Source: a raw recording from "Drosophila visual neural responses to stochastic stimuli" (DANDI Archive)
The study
The authors altered ion channel expression in single cell types of the fruit fly motion-detection circuit and imaged neurons in the optic lobe of living flies during visual stimulation. T4 cells, selective for the direction of moving light edges, receive excitation from Mi1 and Tm3 and inhibition from Mi4 and CT1.

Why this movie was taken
It is one of many recordings collected to compare Mi1 activity in control and channel-manipulated flies; it was not chosen for what it shows. This female overexpresses the potassium channel slowpoke in Mi1. Mi1 neurons carry GCaMP6f (brighter when calcium rises), imaged by two-photon at 930 nm. One fluorescence panel, 195 frames, 0 to 59.69 s of the clip, about 0.31 s apart; each averages 4 raw frames (9413-10192 of 11576), so faster changes are blurred. Times assume 13 Hz; the series header says 3 Hz, taken to be an error. Frames appear already motion-corrected (black margins and jumps possible), smoothed by 1 px, enlarged 2x, with fixed contrast. Horizontal stripes or uniform flicker are probably stray stimulus light. Stimulus content and timing and the scale are not stored; orientation may be rotated or mirrored.

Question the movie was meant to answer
How does calcium in Mi1 neurons vary over time during visual stimulation when slowpoke is overexpressed in them?

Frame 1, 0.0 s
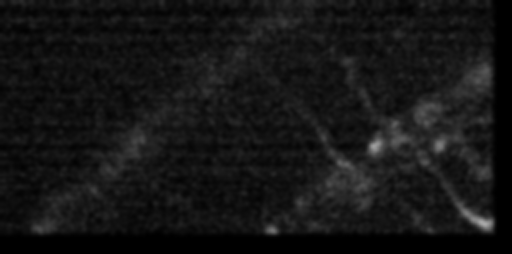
Mi1 neurons are columnar cells of the medulla, roughly one per visual column. From a soma in the outer cortex, each sends a neurite inward with arbors mainly in layers M1, M5 and M9/10. In other work, light increments reduce glutamate release from L1, which together with GABAergic inhibition shapes Mi1's ON response [PMC6845231]; Mi1 then depolarizes in a largely graded way, calcium enters through voltage-gated channels, and cholinergic terminals in M10 excite T4. Slowpoke is a potassium channel opened jointly by calcium and depolarization, so extra copies could curb or shorten calcium rises, although compensation by other conductances could mask this. The recording probes how Mi1 calcium varies with those channels added.

Here Mi1 processes form two faint, roughly parallel oblique bands, probably two arbor layers, with thin neurites running between them along the column axis. Which band is the T4-contacting layer cannot be told from this frame. GCaMP6f is low across most of the arbors but stronger in a first varicosity of one band, in a compact varicosity a little further along it, and in a smooth neurite leaving that band, perhaps toward a soma or a more distal arbor layer. Dim ring-like profiles nearby may be arbors around column cores or somata. One frame cannot separate high calcium from high indicator content or thicker processes, so this is only a dim baseline, with stimulus phase unknown.

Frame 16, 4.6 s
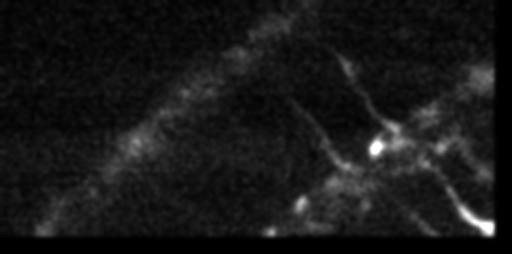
Mi1 calcium probably rises in two steps here, after a first 2.5 s with only a small bump. From 1.5 to 2.2 s the first varicosity gains roughly half, and the compact varicosity and smooth neurite gain less. At 3.1 s GCaMP6f brightens more strongly in both varicosities and the neighbouring arbor, then partly falls by 3.7 s. By 4.6 s the first varicosity, the smooth neurite and much of the opposite arbor band are brighter, while the compact varicosity has dimmed again. Such a spread would fit graded depolarization opening calcium channels in several compartments, with different columns following local light at different times. If so, extra slowpoke has not abolished calcium entry, but without a control its effect on size or duration cannot be judged.

The stripes, probably stray stimulus light, vanish at 3.1 s, as calcium begins to rise, hinting that the stimulus changed, though its polarity is unknown. Movement in depth is a serious alternative: a ring-like profile sharpens at 3.1 s and different neurite stretches come into view, so some brightening may be focus rather than calcium.

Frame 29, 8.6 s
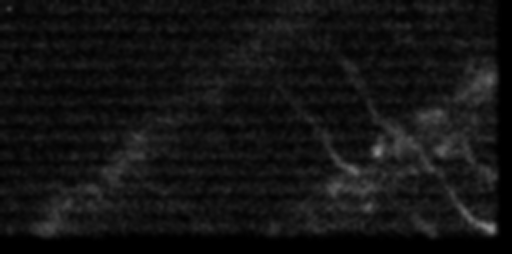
Mi1 calcium probably stays raised, with fluctuations, peaks at about 6.5 s and then falls across the imaged arbors. GCaMP6f in the smooth neurite loses about a quarter near 5.8 s, and less in the first varicosity, before both reach their highest level so far at 6.5 s, together with the main arbor and the nearest part of the opposite band. All then decline steadily to a low level by 8.6 s. A farther patch of the opposite band loses its peak earlier, by 5.2 s, and a varicosity farther along the near band fades gradually from 4.6 s, so compartments or columns follow different time courses.

The final fall is shared by varicosities, neurite and both bands while the same neurites remain traceable, which favours falling calcium over focus loss alone, though small depth shifts persist. It would fit Mi1 repolarizing, calcium channels closing and calcium being cleared; added slowpoke could help, but this cannot be isolated here. The stripes return by 8.0 s, during the fall, after an absence of about 5 s. While they were absent the background varied from frame to frame, so the stray light was probably fluctuating rather than off. This again suggests a link to the stimulus.

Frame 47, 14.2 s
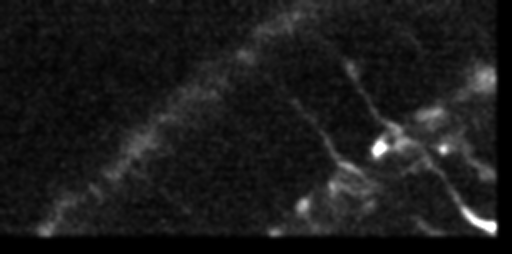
Mi1 calcium probably stays low with small fluctuations until about 12 s, then rises again across both arbor bands. GCaMP6f in the first varicosity recovers modestly at 9.5 and again at 10.5 s and ebbs by 12 s, while the compact varicosity brightens on its own near 11.5 s. Both climb at 13.2 s, then the first varicosity, the smooth neurite, further varicosities of that band and most of the opposite band rise much more strongly by 14.2 s. The compact varicosity gains little after 13.2 s, again suggesting that compartments or columns differ in timing.

A shared rise fits renewed depolarization opening calcium channels, so calcium entry remains repeatable despite added slowpoke. Thin neurites also sharpen at 14.2 s, so a focus shift may exaggerate it.

The stripes vanish by 12.9 s, again just before calcium rises, after a striped phase of about 5 s that matches the preceding stripe-free one. The average background hardly differs between the phases, but it is steady with stripes and varies between frames without them. The stimulus may therefore alternate between steady and fluctuating light of similar mean brightness, with Mi1 calcium higher in the fluctuating phase, as a cell responding mainly to increments would be.

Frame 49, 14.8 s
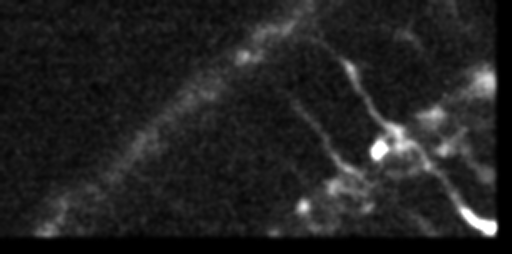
Mi1 calcium probably keeps climbing for another 0.6 s, most strongly along one neuron's main process but with several neighbours joining. GCaMP6f roughly doubles in the thin neurite, strengthens stepwise in the arbor beside the first varicosity and the stretch joining the smooth neurite, and also rises in the neighbouring arbor and in the part of the opposite band nearest this process. The farther part of that band stays about level. The first varicosity and smooth neurite are near display saturation, so their peak cannot be judged.

These parts now look like one continuous Mi1 process, running from the opposite band through this arbor and out along the smooth neurite. If that neurite leads outward, to the soma or a distal arbor, the opposite band is probably the deeper one, perhaps M9/10, where Mi1 contacts T4. Graded depolarization spreading along the process could raise calcium in all its parts together.

Focus still matters: the compact varicosity just beyond this process softens and resolves into a branched profile, suggesting a small depth shift that may contribute to the brightening.

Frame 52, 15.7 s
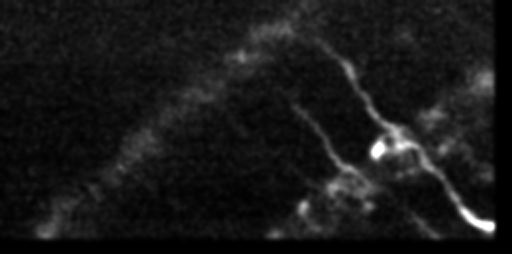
Mi1 calcium probably peaks at about 15.1 to 15.4 s and then falls a little in nearly all imaged compartments by 15.7 s. GCaMP6f in the main process, its arbor and the nearest part of the opposite band drops by about a fifth to a third within one frame, and the saturated areas of the first varicosity and smooth neurite shrink to half or two thirds, though both stay very bright. The compact varicosity beyond that process fades first, by 15.4 s. The second varicosity, which lies farther along the near band beyond the neighbouring arbor, and that arbor itself decline from 15.1 s.

A drop shared by process, arbors and opposite band would fit a partial repolarization with calcium still well above rest, as when light reaching these columns briefly dims. Whether added slowpoke speeds it cannot be told without a control.

Depth movement is an alternative for the uneven part: both thin neurites stay crisp while the compact varicosity blurs, so its early fading may be focus.

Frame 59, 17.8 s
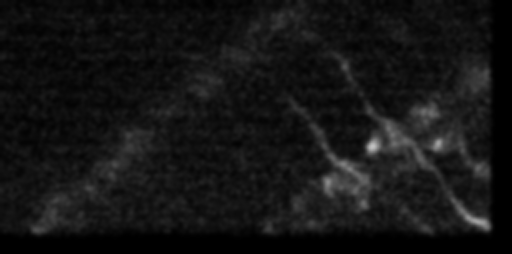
Mi1 calcium probably rebounds briefly, with a second peak near 16.3 s, then falls over roughly 1.5 s along the whole main process. GCaMP6f rises again by 16.3 s in the first varicosity, arbor, neighbouring arbor and nearest part of the opposite band, while the compact varicosity recovers too. It then drops in all of them, reaching about half of that peak in the first varicosity and smooth neurite and less in the main process by 17.8 s. The frame at 17.5 s is blurred by movement, but at 17.8 s the neurites are crisp again and still dim, which favours falling calcium over focus loss. Repolarization, closing calcium channels and calcium clearance would fit; whether added slowpoke helps remains untested.

The second varicosity falls earliest, by 16.9 s. The neighbouring Mi1 arbor loses proportionally less and its thin neurite keeps most of its signal, so columns probably differ in local input or starting level.

Faint stripes return at 17.8 s, again about 5 s after they vanished and as calcium falls, which strengthens the link between the stripe-free phase and high calcium.

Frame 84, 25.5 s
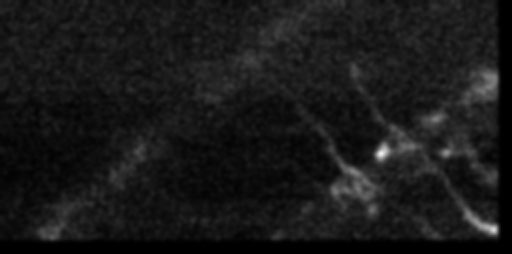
Mi1 calcium probably keeps falling to a trough from about 19 to 21.5 s, then recovers partially and unevenly. GCaMP6f is weak in the varicosities, main process, neighbouring arbor and opposite band by 19.1 s, with only a small bump near 20 s. It creeps up from 22 s, jumps at 24.0 s, and is strongest around 24.3 s in the first varicosity and smooth neurite, easing by 25.5 s. The main process only regains about its 17.8 s level, well below its earlier peak, while the neighbouring arbor holds its gain as the first varicosity declines. A weaker depolarization, or local input differing between columns, would fit, but these structures also sharpen and blur, so focus contributes.

Calcium entry recurs again despite added slowpoke; whether the channel limits its size cannot be judged without a control.

The stripes accompany the trough and are gone by 23.1 s, after another phase of about 5 s, and calcium rises about a second later. The background then varies between frames again, with a diffuse haze at 24.3 s and darker frames around it, so the haze fits fluctuating light rather than a lasting brightening.

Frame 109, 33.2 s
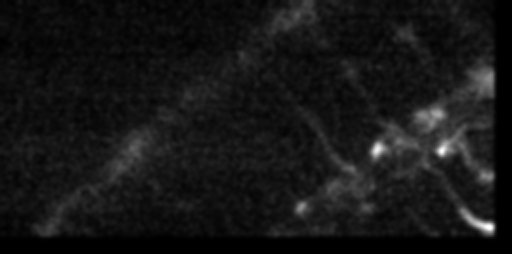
Mi1 calcium probably peaks twice more, then falls into a trough and starts to rise again, although the imaged depth also changes. GCaMP6f in the first varicosity and smooth neurite peaks briefly at 26.2 s, drops by 26.8 s, and brightens again at 28.0 s. The neighbouring arbor is highest from 26.5 to 28.0 s, partly between those peaks, so its column follows a different course. Nearly all processes are dim and blurred at 29.5 s, so that drop is partly movement, but the first varicosity and smooth neurite remain weak to 32.9 s when detail returns, which supports lower calcium. They recover by 33.2 s, as expected if renewed depolarization reopened calcium channels. Calcium entry therefore still recurs with added slowpoke.

Varicosities beyond the main process brighten earlier, from about 30.2 s and most at 31.7 s, while the neighbouring arbor stays weak. Different local light could explain this, but a new process appears near the opposite band and the neighbouring neurite fades, so a depth shift is at least as likely.

Stripes begin at 28.0 s, just as the last peak ends, persist through the trough and vanish at 33.2 s with the rise, keeping the cycle of about 5 s per phase.

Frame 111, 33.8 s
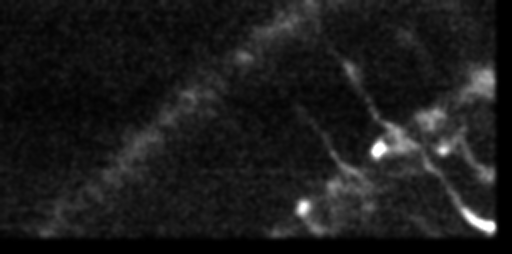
Mi1 calcium probably rises further across the imaged arbors, while the plane returning to the main process exaggerates the gain there. Over about 0.6 s GCaMP6f increases by half or more in the first varicosity and smooth neurite, roughly doubles in the arbor beside the first varicosity, the second varicosity and the nearest part of the opposite band, and also rises in the neighbouring arbor. Such a broad, joint rise fits continuing depolarization and calcium entry despite added slowpoke, beginning as the stripes vanish.

Focus contributes: the main process reappears as a continuous thread from near the opposite band to the smooth neurite, and the extra process near that band fades. The compact varicosity beyond the process dims only slightly, so an exchange between planes cannot account for most of the brightening. The shift seen at 33.2 s was therefore largely reversed.

Saturation in the first varicosity and smooth neurite hides their peak.

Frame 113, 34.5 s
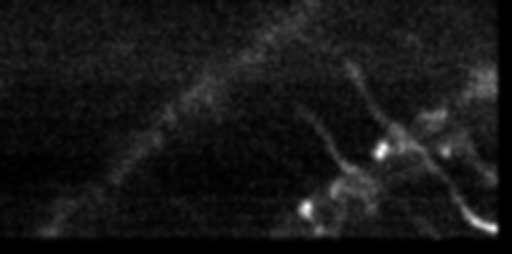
Mi1 calcium probably begins to fall here, within about 0.7 s of the last rise. GCaMP6f drops first, by 34.2 s, in the second varicosity, in the compact varicosity and branch beyond the main process, and in the smooth neurite, whose saturated stretch shrinks to a third, while the first varicosity stays largely saturated. By 34.5 s the first varicosity also leaves saturation, and the main process, its arbor and much of the opposite band dim. Repolarization, closing calcium channels and clearance would fit; added slowpoke could hasten this, but cannot be isolated.

The early step is partly depth movement, since the compact varicosity blurs at 34.2 s and the second varicosity regains most of its signal by 34.5 s. The compact varicosity sharpens again by 34.5 s yet stays dimmer than before, and the main process remains traceable, favouring some real decline. The neighbouring arbor and its neurite hold their signal, perhaps through different local light or a plane now better centred on them.

Uneven horizontal bands of background are visible at 34.5 s, without the fine stripes, as expected if light is still fluctuating in this phase.

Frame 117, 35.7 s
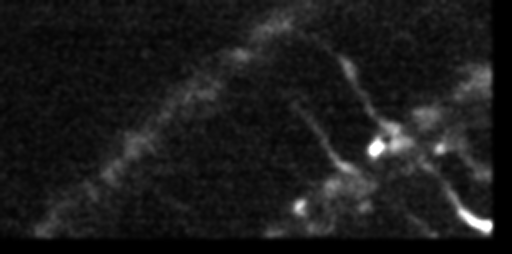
Mi1 calcium probably rises again in the main process after a dip of only about 0.6 s. GCaMP6f drops in the first varicosity, smooth neurite and main process at 34.8 s, stays low at 35.1 s, then climbs steeply, and by 35.7 s the varicosity and smooth neurite are saturated. The adjoining arbor, a swelling farther along the process and patches of the opposite band also end brighter than at 34.5 s. Renewed depolarization opening calcium channels in several compartments would fit, again despite added slowpoke.

The dip is less secure: the compact varicosity beyond the process brightens as the first dims, as a depth shift would produce, so part of the dip may be focus. The fall I described at 34.5 s therefore led to only a brief dip.

The rise is firmer, because the compact varicosity keeps its signal, rather than fading in exchange, while the first varicosity recovers. The second varicosity falls lowest at 35.1 s and regains most of its 34.5 s signal.

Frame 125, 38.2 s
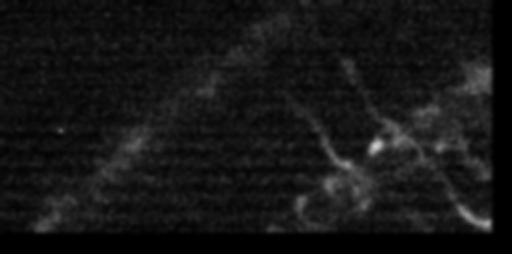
Mi1 calcium probably holds high for about a second, then falls over roughly 1.3 s along the main process. GCaMP6f stays saturated in the first varicosity and smooth neurite to about 36.9 s. Both shrink by 37.2 s and leave saturation almost entirely by 38.2 s, when the adjoining arbor, main process and much of the opposite band are also dimmer. The process remains sharply traceable at 37.8 s, and the compact varicosity beyond it shows no lasting gain to offset the loss, so a depth shift alone is unlikely. Repolarization, calcium channel closure and clearance would fit; whether added slowpoke hastens them cannot be told.

The second varicosity fades earlier, by 36.6 s, but later resolves into a curved branch, so focus probably contributes. The neighbouring neurite keeps most of its signal, again suggesting different local input or focus.

Stripes reappear only at 38.2 s, about 5 s after they vanished and after most of the fall. The fall therefore began within the stripe-free phase and need not have been triggered by its end.

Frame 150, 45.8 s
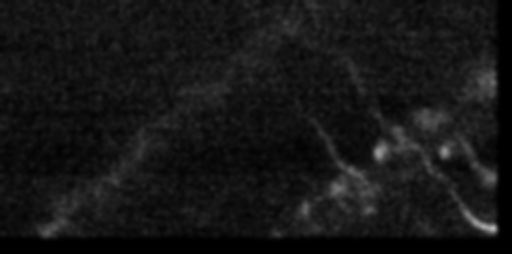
Mi1 calcium probably finishes falling into a trough of about five seconds, then rises in two short peaks and drops again. By 39.4 s GCaMP6f has dropped in the first varicosity, smooth neurite, both arbors and the opposite band. It stays low to 43.4 s apart from small bumps between 40.3 and 41.2 s. It then rises to 44.3 s, dips for a frame, and peaks at 45.2 s, when the first varicosity and smooth neurite reach saturation, before falling by about half by 45.8 s.

The peak at 45.2 s is shared by the main process, its arbor, the neighbouring arbor and both a near and a farther patch of the opposite band, which favours renewed depolarization and calcium entry in several compartments. The compact varicosity joins the first peak but not the second, so local input or focus also matters. The quick rise and fall, within about 0.6 s each, show that Mi1 calcium can still change briskly with added slowpoke; whether the channel limits its size cannot be judged.

Stripes accompany the trough from 38.2 s and vanish by 43.4 s, shortly before the rise, so the cycle of about 5 s per phase continues.

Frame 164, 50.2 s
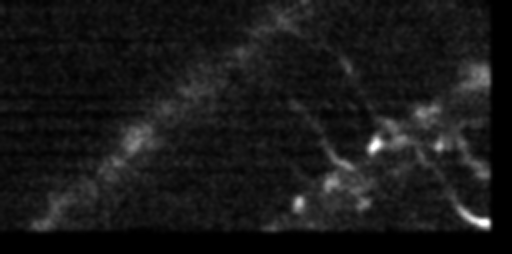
Mi1 calcium probably peaks at 46.5 to 46.8 s, falls over about 2 s, then rises again within about 0.7 s. GCaMP6f first brightens together in the first varicosity, the compact varicosity and branch beyond it, and the smooth neurite, then wanes in the first varicosity and smooth neurite to their lowest by 48.9 s. The frame at 49.5 s is blurred by movement, but the low persists in sharper frames, so it is probably real.

By 50.2 s the first varicosity and smooth neurite are near saturation, and the second varicosity and much of the opposite band are brighter than at 45.8 s. Renewed depolarization opening calcium channels would fit, so calcium entry still recurs despite added slowpoke. The compact varicosity barely shares this rise, having brightened earlier, at 48.9 s, and the second varicosity sharpens abruptly, so a depth shift probably exaggerates it.

One patch of the opposite band brightens by 48.0 s, as the main process fades, perhaps another column with different local light, or focus.

Stripes return at about 48 s during the fall and are still present at 50.2 s. This is the first clear rise within a striped phase, so the stripes predict low calcium on average but not at every moment.

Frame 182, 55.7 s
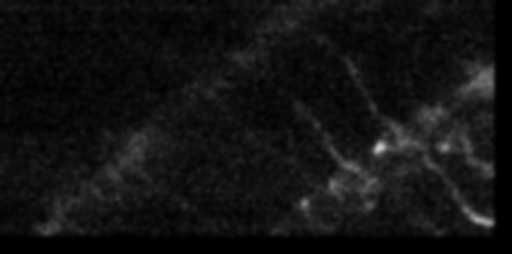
Mi1 calcium probably completes another fall, rise and fall. GCaMP6f peaks at 50.5 s, wanes to about 52.3 s in the first and second varicosities and the smooth neurite, stays fairly low at 52.9 s, then steps up within one frame at 53.2 s. It stays raised with fluctuations to 55.1 s, with the first varicosity and smooth neurite partly saturated again and the second varicosity highest from 54.2 s. All have dimmed by 55.7 s.

The joint rise favours depolarization reopening calcium channels, still possible despite added slowpoke. The last fall is relatively convincing because both thin neurites remain crisp and continuous while dim, as expected from repolarization and calcium clearance. The trough near 52 s is less secure, since several arbors blur.

One end of the opposite band is brightest from 50.5 to 51.4 s and again at 52.9 s, outlasting the main process's peak, and fades by 53.8 s. Its column may receive different local light, though a tilted depth shift could mimic this.

Stripes accompany the trough and vanish at 53.2 s, in the same frame as the step up. The final fall comes within the stripe-free phase, so calcium also fluctuates inside that phase, as expected if the light itself is fluctuating.

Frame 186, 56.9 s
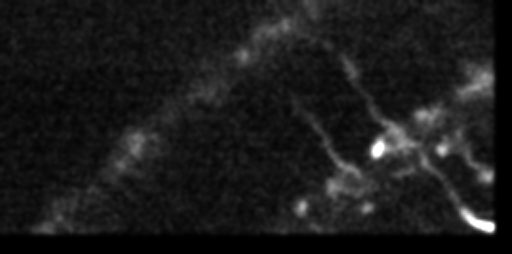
Mi1 calcium probably rises again within about 0.9 s of the last low, in one of the more widely shared rises of the clip. After a dim, slightly blurred frame at 56.0 s, GCaMP6f climbs steeply in the smooth neurite, first varicosity and second varicosity by 56.3 s, and the first varicosity and smooth neurite are saturated by 56.9 s. The adjoining arbor and main process follow more gradually. The compact varicosity, the swelling on the branch beyond it and patches of the opposite band are clearly brighter by 56.9 s, and the neighbouring arbor has gained about 40 percent.

Because the compact varicosity and the neighbouring arbor gain along with the main process, rather than in exchange, graded depolarization opening calcium channels across compartments is favoured over a depth shift, and calcium entry persists despite added slowpoke. The apparent lead of the first varicosity may simply reflect more indicator there. Focus still adds something, since a short branch appears below the arbor. The neighbouring thin neurite changes little. No stripes are present, so this rise, like most large ones, belongs to a stripe-free phase.

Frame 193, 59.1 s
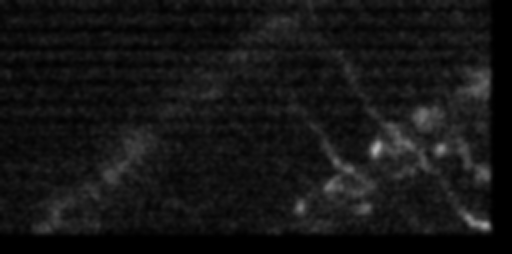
Mi1 calcium probably holds near its peak for a little over a second, to 58.2 s, then falls across the imaged arbors within about 0.9 s. GCaMP6f stays saturated in the first varicosity and smooth neurite to 58.2 s, while the main process and its arbor keep climbing to that time. The neighbouring arbor, the second varicosity and the opposite band continue their earlier rise and peak near 57.5 s, so the neighbouring column shares this event and begins to decline first.

By 58.5 s the opposite band and neighbouring arbor have waned and the first varicosity and smooth neurite are falling; by 59.1 s most processes are dim. Repolarization, calcium channel closure and clearance would fit, with slowpoke's share untestable without a control.

The compact varicosity sharpens at 58.8 s as the main process fades, so a depth shift contributes, but it ends dimmer than at 56.9 s, favouring a real net fall. Stripes reappear faintly at 58.2 s, as the fall starts and about 5 s after they vanished, and are strong by 59.1 s; their dark bands may slightly exaggerate the low.

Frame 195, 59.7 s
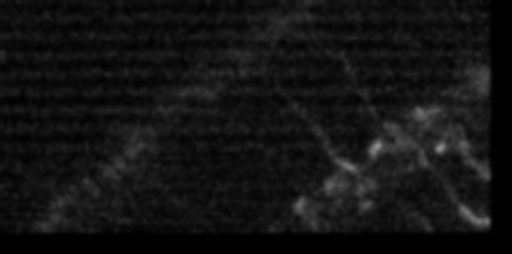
Mi1 calcium probably stays low after the fall to 59.1 s, with at most a little further decline. GCaMP6f weakens slightly in the first varicosity and smooth neurite by 59.4 s and then levels off, and the opposite band remains dim. The arbor beside the first varicosity is crisp at 59.4 s but blurs by 59.7 s, while the compact varicosity sharpens and the smooth neurite's thin connection to the main process reappears. These opposing changes suggest small depth shifts, so the slight dimming is not secure evidence of continued clearance. Stripes persist, though weaker at 59.4 s.

The fall described at 59.1 s is thus supported, since no structure rebounds. Over the clip, the stripes come and go on a cycle of about 10 s, roughly 5 s each way, and Mi1 calcium is on average higher in the stripe-free phases, about 1.7 times in the first varicosity. Within those phases it rises and falls irregularly over about one to several seconds, often in several compartments together, as expected if fluctuating light repeatedly drives graded depolarization and calcium channel opening. Added slowpoke does not abolish these rises; whether it shrinks or shortens them needs matched control flies and the stimulus record.

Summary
Mi1 neurons carry brightness signals through medulla columns. In other work, light increments relieve L1's glutamatergic inhibition, with GABAergic inhibition also shaping the response [PMC6845231]; Mi1 depolarizes gradedly, calcium enters, and its terminals excite T4. Slowpoke opens with calcium and depolarization, so extra copies could curb these rises.

Here GCaMP6f reports calcium rising and falling in two arbor bands, the processes between them and a smooth neurite that perhaps leads to a soma or a distal arbor. The stripes of stray light alternate on a cycle of about 10 s: absent from about 3 to 8, 13 to 18, 23 to 28, 33 to 38, 43 to 48 and 53 to 58 s, and present between. Average calcium in the first varicosity is higher in every stripe-free phase than in any complete striped phase, about 1.7 times overall. Peaks come at 6.5, 15.1, 24.3, 26.2, 28.0, 33.8, 36, 45.2, 46.8, 54.2 and 58.2 s, with one clear exception, at 50.5 s, inside a striped phase. Lows fill most of the striped phases. Depolarization followed by repolarization and calcium clearance would fit. Depth movement exaggerates several changes, notably at 14.8, 29.5 and 33.8 s.

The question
Partly answered. Mi1 calcium follows a cycle of about 10 s and, within its active half, fluctuates over about one to several seconds, often with several compartments rising together, so slowpoke overexpression does not abolish calcium entry. The low at 0.0 s, high at 15.1 s and low at 59.7 s show the range. The best supported changes are the joint rise at 56.3 to 56.9 s and the falls at 17.8, 38.2 and 55.7 s, when thin neurites stay crisp while dimming. Background light has nearly the same mean in both phases but is steady with stripes and fluctuates between frames without them, so the stimulus probably alternates steady and fluctuating light. That is an inference from stray light, not a stimulus record. In clips from two control flies Mi1 calcium also best fits a period of about 10 s and varies over a similar relative range, so the cycle is not peculiar to slowpoke; the phase relation to stripes differs between flies. The movie cannot show whether slowpoke shrinks, shortens or otherwise changes responses: the flies, imaged regions and stimulus segments are not matched, display saturation hides peaks, four-frame averaging blurs fast kinetics, and depth shifts mix with calcium.

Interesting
1. The smooth neurite, far from the visible arbors, rises and falls with the first varicosity throughout (correlation 0.98, no lag at 0.3 s resolution; for example 33.8, 57.8, 59.7 s). Calcium channels there, or depolarization or calcium spreading from arbors, could explain it. The shared timing is sure; the mechanism is a guess. Faster imaging along the neurite, with local channel tagging, could test it.

2. The neighbouring Mi1 arbor sometimes follows a different course, peaking at 26.5 to 27.4 s while the first varicosity is low, and losing less at 17.8 s. Columns may see different local light. Confidence is low to moderate, because focus differs between them. Mapping receptive fields with a calcium-independent red marker would separate these.

3. One end of the opposite band is brightest at 50.5 to 51.4 s and again at 52.9 s, in a striped phase and after the main process has faded. This could be column-specific input or, if the band is M9/10, compartment-specific calcium handling. Confidence is low, since a tilted depth shift could mimic it. Volumetric imaging of single labelled Mi1 cells, with and without extra slowpoke, could decide.

